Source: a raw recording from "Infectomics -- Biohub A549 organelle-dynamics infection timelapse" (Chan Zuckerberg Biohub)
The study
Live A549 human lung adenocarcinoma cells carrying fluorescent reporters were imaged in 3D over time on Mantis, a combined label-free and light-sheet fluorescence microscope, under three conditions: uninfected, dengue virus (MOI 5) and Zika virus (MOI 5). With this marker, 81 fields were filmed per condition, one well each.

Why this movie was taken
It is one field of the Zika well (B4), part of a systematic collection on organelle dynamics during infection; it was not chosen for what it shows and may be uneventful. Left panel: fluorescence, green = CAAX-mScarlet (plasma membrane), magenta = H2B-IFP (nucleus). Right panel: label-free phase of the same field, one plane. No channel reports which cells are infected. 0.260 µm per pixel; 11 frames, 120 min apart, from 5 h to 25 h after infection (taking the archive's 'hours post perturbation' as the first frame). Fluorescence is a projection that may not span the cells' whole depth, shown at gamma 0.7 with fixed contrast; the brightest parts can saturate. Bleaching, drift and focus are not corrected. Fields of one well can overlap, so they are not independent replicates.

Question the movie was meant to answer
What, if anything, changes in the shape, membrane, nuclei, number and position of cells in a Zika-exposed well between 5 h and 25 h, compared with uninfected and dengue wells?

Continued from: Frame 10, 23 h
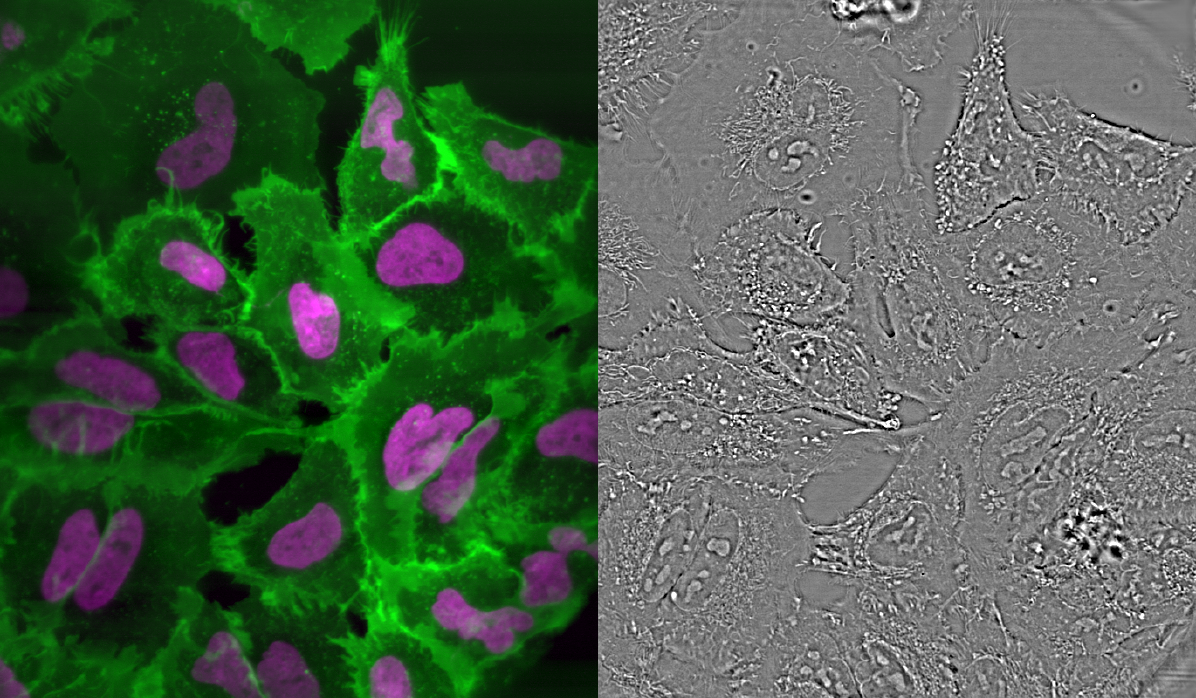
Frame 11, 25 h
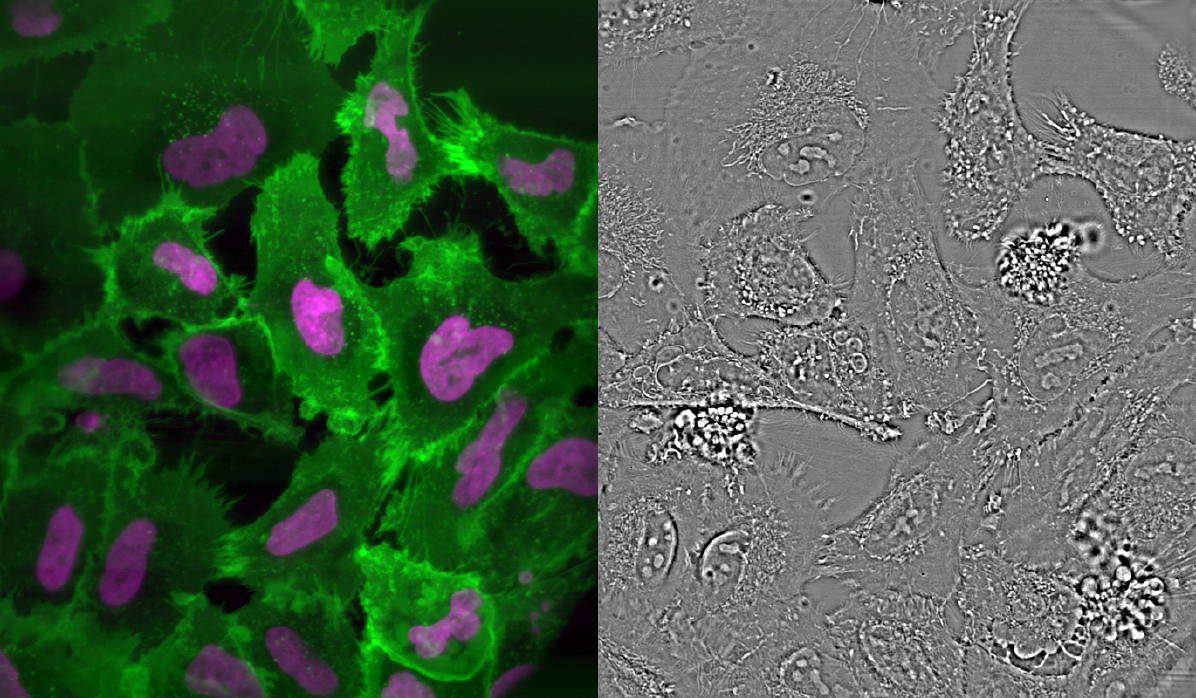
Cell death has become the main event: three cells that were spread with intact nuclei at 23 h have collapsed within two hours. Each site now holds a cluster of refractile beads in phase, as when a dying cell contracts and blebs. The cell between the central group and the upper pair has lost its large, smooth H2B mass from view, probably because its remains lifted above the projected depth. In the left sheet, only a small, round H2B body replaces one of two stacked nuclei. At lower right, several H2B fragments replace a lobed nucleus, next to the older flattened debris. Such condensed, fragmented chromatin favours apoptosis.

Neighbours are already responding. The cell with the deeply lobed nucleus pushes a CAAX-dense ruffle into the emptied space, though the lower opening has widened again. Between the central sisters an H2B thread still crosses the contact but stops several micrometres short of the left nucleus, as if detached there.

This clustered death is the strongest candidate yet for Zika cytopathic effect. A second field of this well also filled with such bodies from 17–19 h, three uninfected fields showed none, and one dengue field had two at 23–25 h. That favours an effect of exposure, but each condition is a single well. In other work, low-dose Zika left wild-type A549 confluency unaffected over six days because RIG-I signalling protected the cells [PMC7349056], so such early death at this higher dose cannot be assumed to be viral.

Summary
This A549 sheet behaved as a dynamic epithelium in which crawling, division and eventually death set how much substrate was covered. At 5 h, cells with CAAX-dense ruffles surrounded a large gap, and one had fragmented chromatin. That cell apparently divided by 7 h. Its daughters separated but kept a chromatin bridge, seen as an H2B thread from nucleus to nucleus at 9 h, stretched at 11 h and visible again at 17–21 h; by 23–25 h it no longer visibly reached the left nucleus. Tracking them across two-hour gaps is partly inference. A second dividing pair also trailed an H2B bridge at 11 h. Other cells also cycled: one was in clear anaphase at 15 h and had probably produced two flat interphase neighbours by 17 h. Migration, spreading and division cut the cell-free area from roughly 29% of the field at 5 h to about 7% at 23 h, and visible nuclei rose from roughly 16 to the low twenties by 21 h, with cells also crossing the field's edges. Probable death began at 19 h, when one nucleus vanished under a refractile body. At 25 h, three more sites held refractile clusters, two with small H2B bodies, where intact nuclei had lain. A neighbour spread into one vacated space, but holes reopened and visible nuclei fell to about 20.

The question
The movie answers this partly: it shows what changed in this field, but not whether Zika caused it. Cells stayed adherent and motile, filled much of the gap (5, 11, 15 and 21 h), and kept dividing (7, 15 and 17 h). Gap filling and division also occurred in three uninfected fields, so they are not Zika effects. CAAX-rich ruffles and contacts shifted with movement, and H2B signal fell in every condition, as bleaching would cause. Several notched nuclei were whole in phase, so the projection made them look indented; lobing is not a sign of infection here. The late change that differs is death: refractile clusters appear from 19 h here and from 17 h in a second field of the same well, not in the three uninfected fields, and only a few times in one dengue field (two at 23–25 h). This favours a Zika cytopathic effect, but fields of a well are not independent, only one well per condition exists, and infection is not reported. Replicate wells, more fields and viral-antigen staining would be needed.

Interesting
1. The presumed sisters tolerated an H2B bridge from 9 h to at least 21 h, still spreading and migrating, within the 3–20 h such bridges last in other cells [PMC10131833]. It probably reflects dicentric or entangled chromosomes from the abnormal mother. I am confident of the bridge, less of its origin. Faster 3D imaging with BAF or lamin markers, followed by DNA-damage staining, would show whether it broke near the left nucleus at 23–25 h.

2. Rounded, ring-like bodies appear in phase in living cells beside the left-sheet death at 25 h. They could be engulfed apoptotic fragments or large vacuoles, which Zika induces from ER in other cells [PMC6971992]. Confidence is low. ER and lysosome markers plus viral-antigen staining would separate these.

3. The upper-left nucleus curves around CAAX puncta and dense granules at 23–25 h. Zika gathers ER into large perinuclear replication compartments in other cells [PMC10754076], but ordinary Golgi and endosomes in a spread cell would look the same. The indentation is clear, its cause is not. Staining for NS3 or double-stranded RNA, with Golgi and ER markers, would test it.

